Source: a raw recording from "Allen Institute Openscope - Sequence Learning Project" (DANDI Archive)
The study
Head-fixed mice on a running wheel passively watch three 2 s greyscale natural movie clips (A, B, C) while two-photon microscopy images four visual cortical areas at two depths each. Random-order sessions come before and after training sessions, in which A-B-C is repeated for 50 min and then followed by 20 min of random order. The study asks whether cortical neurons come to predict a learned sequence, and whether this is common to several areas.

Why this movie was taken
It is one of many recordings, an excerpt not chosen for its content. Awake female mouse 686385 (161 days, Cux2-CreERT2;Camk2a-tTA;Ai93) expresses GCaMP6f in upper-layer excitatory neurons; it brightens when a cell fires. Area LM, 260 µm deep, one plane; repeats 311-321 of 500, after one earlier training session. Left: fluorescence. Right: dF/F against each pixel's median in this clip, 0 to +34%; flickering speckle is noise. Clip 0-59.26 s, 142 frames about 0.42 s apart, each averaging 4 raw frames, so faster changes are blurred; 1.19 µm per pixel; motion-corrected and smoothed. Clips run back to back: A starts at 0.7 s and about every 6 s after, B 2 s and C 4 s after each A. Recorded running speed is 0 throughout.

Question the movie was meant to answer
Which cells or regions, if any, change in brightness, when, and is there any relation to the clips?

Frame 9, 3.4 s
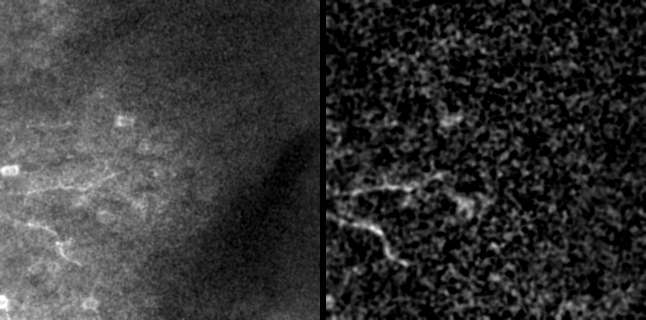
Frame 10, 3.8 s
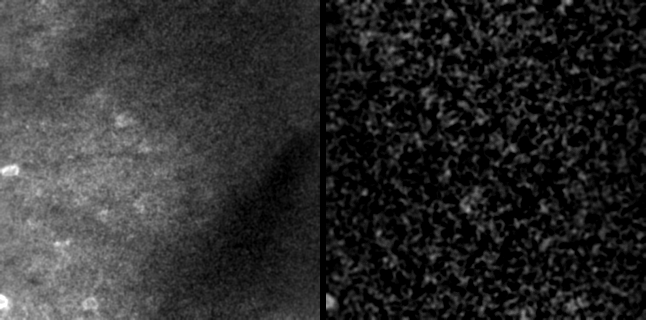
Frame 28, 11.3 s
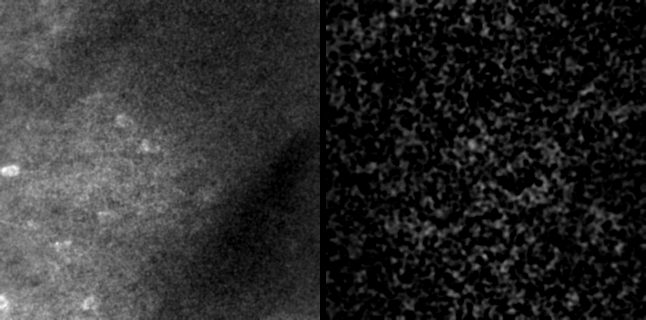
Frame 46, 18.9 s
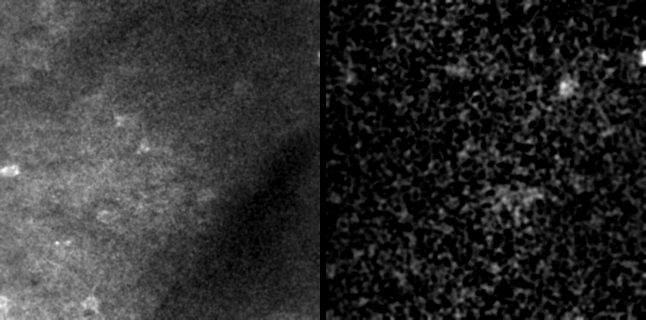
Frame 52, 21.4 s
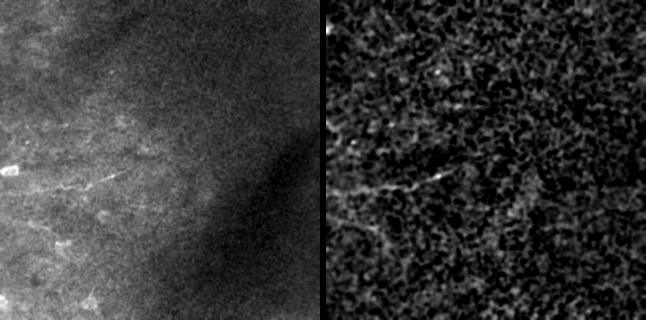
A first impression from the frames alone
Dendritic events follow clip changes whichever clip begins. Seen: the five events begin about 0.7 s (3.4 s) and 0.2 s (21.0 s) into B, 0.6 s (29.4 s) and 0.5 s (35.3 s) into C, and 0.7 s (31.5 s) into A. All start in the first half of a clip. The notes rejected locking to one clip but did not fold on the 2 s clip period. Inference: the branches may receive a generic transition signal, such as scene-cut input or feedback at clip onset, and not a code for clip content. Five events in one minute could still be chance.

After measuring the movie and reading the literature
Dendrite flashes are real; clip-change timing unproven
Branches of what is probably one nerve cell lit up together five times in a minute, and once in a recording a week later, but whether they do so just after a change of film clip could not be shown, because the apparent timing depends on how each start is defined.

The test the claim needs, an onset histogram over the whole session at the raw rate with grey screen as control, cannot be run from this excerpt. The tests that can be run do not support the timing.

The branches are real. An arc, two faint processes, a long upper branch and a curved lower branch enter from the left. In 5 of 5 events at least three segments brighten together, and in 3 of 5 all five do. Because the masks came from these frames, each event was re-measured with a mask from the other four: all remain, at 10-21%. Single fluorescence frames show them and the field does not drift, so projection or motion did not make them. That they belong to one cell with a soma out of view is inference; the bright left-edge cells do not follow them (r=0.10, -0.02).

The timing depends on definition. The reader used peaks for four events and the rise for the fourth, giving 5 of 5 in the first half of a clip and p=0.011. Peaks throughout give 4 of 5 (p=0.11), first frames above noise 4 of 5 (p=0.21), sub-frame fits p=0.09. Shuffling the intervals between events gives p=0.09-0.35, including 0.09 for the reader's own list. The period was chosen after looking, averaging to 0.42 s blurs onsets enough to move event 2 across a cut, and about 25 of 30 changes produced nothing.

The same field was imaged twice more. One event with the same shape appears a week later, in random order and during running, early in a C clip (template z 24.4, controls at most 9.2); it lowers the six-event value to p=0.052, which favours the reader but is post hoc. In the other session there is none across about 29 changes, although half-size injected events were found, if the plane is the same. Active sites in 4 of 4 movies show no clip-start preference, while a weak clip-period rhythm in the field mean stands out in 3 of 4, not in this one; visual drive or stray light could cause it.

A generic transition signal is neither shown nor excluded. The simplest account is sparse branch-wide activity. The nearest known work is PMC6974354, on global dendritic events in V1 layer 5; what is left here is one example in LM. The variable branch ratio, 0.63 to 1.30, shows the events are not identical.

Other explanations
1. Generic transition-linked drive, any clip, about 15%. For: early-leaning phases in five and six events, three different clips; whole-field mean carries a weak 0.35-0.60% rhythm at the clip period, above all tested neighbouring periods in 3 of 4 movies. Against: about 5 of 30 changes have an event here and 0 of about 29 in rec_16015164; active sites show no clip-start preference (first half 18/34, 24/47, 39/67, 92/171; R p 0.13-0.88); this movie's own field rhythm does not stand out (rank 0.23); interval shuffles p 0.09-0.35. Four grey onsets without an event are uninformative.
2. Unreliable responses to features early in particular clips, about 8%. For: B, B, C, A, C allows several preferred episodes. Against: too few repeats to test.
3. Local dendritic spikes as the main account, about 2%. For: branch ratio varies; at frame 76 the lower branch rises first (7.9% against 1.9%). Against: at least three segments take part in 5 of 5 events. No soma recorded, so untested.
4. Artefact of motion, projection or averaging, under 1% for the branches: seen in single fluorescence frames, no drift, same shape a week later. For the timing, averaging matters greatly: 0.42 s frames and unknown stamping move event 2 across a cut, and a 59 s excerpt holds only five events.

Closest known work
Nearest: PMC6974354 (opened, passages): V1 layer 5 apical dendrites in awake mice; sibling branches r=0.92, mostly global events coupled to the soma, coupling unchanged by visual stimulation or running. Same: branch-wide events. Differs: layer 5, V1, soma recorded. Left as new here: only the LM, Cux2-line example; no new principle.
PMC10849505 (opened, passages): V1 layer 2/3, trained grating sequences; after training more cells are active at or near element onset or just before the next transition. Same: learned sequence, transition-aligned activity. Differs: V1 somata, 250 ms gratings.
PMC8397750 (opened, passages): V1 layer 2/3 responses to repeated natural movies are sparse, episodic, with variable gain. Differs: somata; episodes fixed to movie time, not cuts.
PMC10192216 (opened, passages): earlier OpenScope data, same mouse line, somata or apical dendrites tracked over days. Differs: separate planes; inconsistent-stimulus design.
PMC10860604 (abstract only): pattern-violation responses evolve differently in somata and distal dendrites. Differs: violations, not ordinary cuts.

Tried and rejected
Folding on the clip period with four onset definitions and two nulls: only the reader's mixed list passes, and only against random times. Temporal grouping: four of five events within 14.3 s has chance probability 0.16, so it is no evidence of a bout. Automatic events at other active sites: no clip-start preference in 4 of 4 movies. Edge and corner cells as parent soma: rejected on correlation. Template in rec_16015164: best z 3.3 with the two-branch template (5.4 at an offset with the full one, frame 130, not branch-shaped by eye), below all seven controls (up to 10.2). Injected frames 9 and 77 at full and half size, at three offsets, ranked first in 12 of 12 (z 9-51), but this assumes the branches lie in that plane. The template is not fully specific: frame 104 of rec_16015180 scores z 11.1 and is another cell (upper branch 0.1%); at frame 139 a cell body also lights beside the lower branch. Not run because the data are not here: full-session onset histogram at raw rate, and grey-screen comparison with enough events.

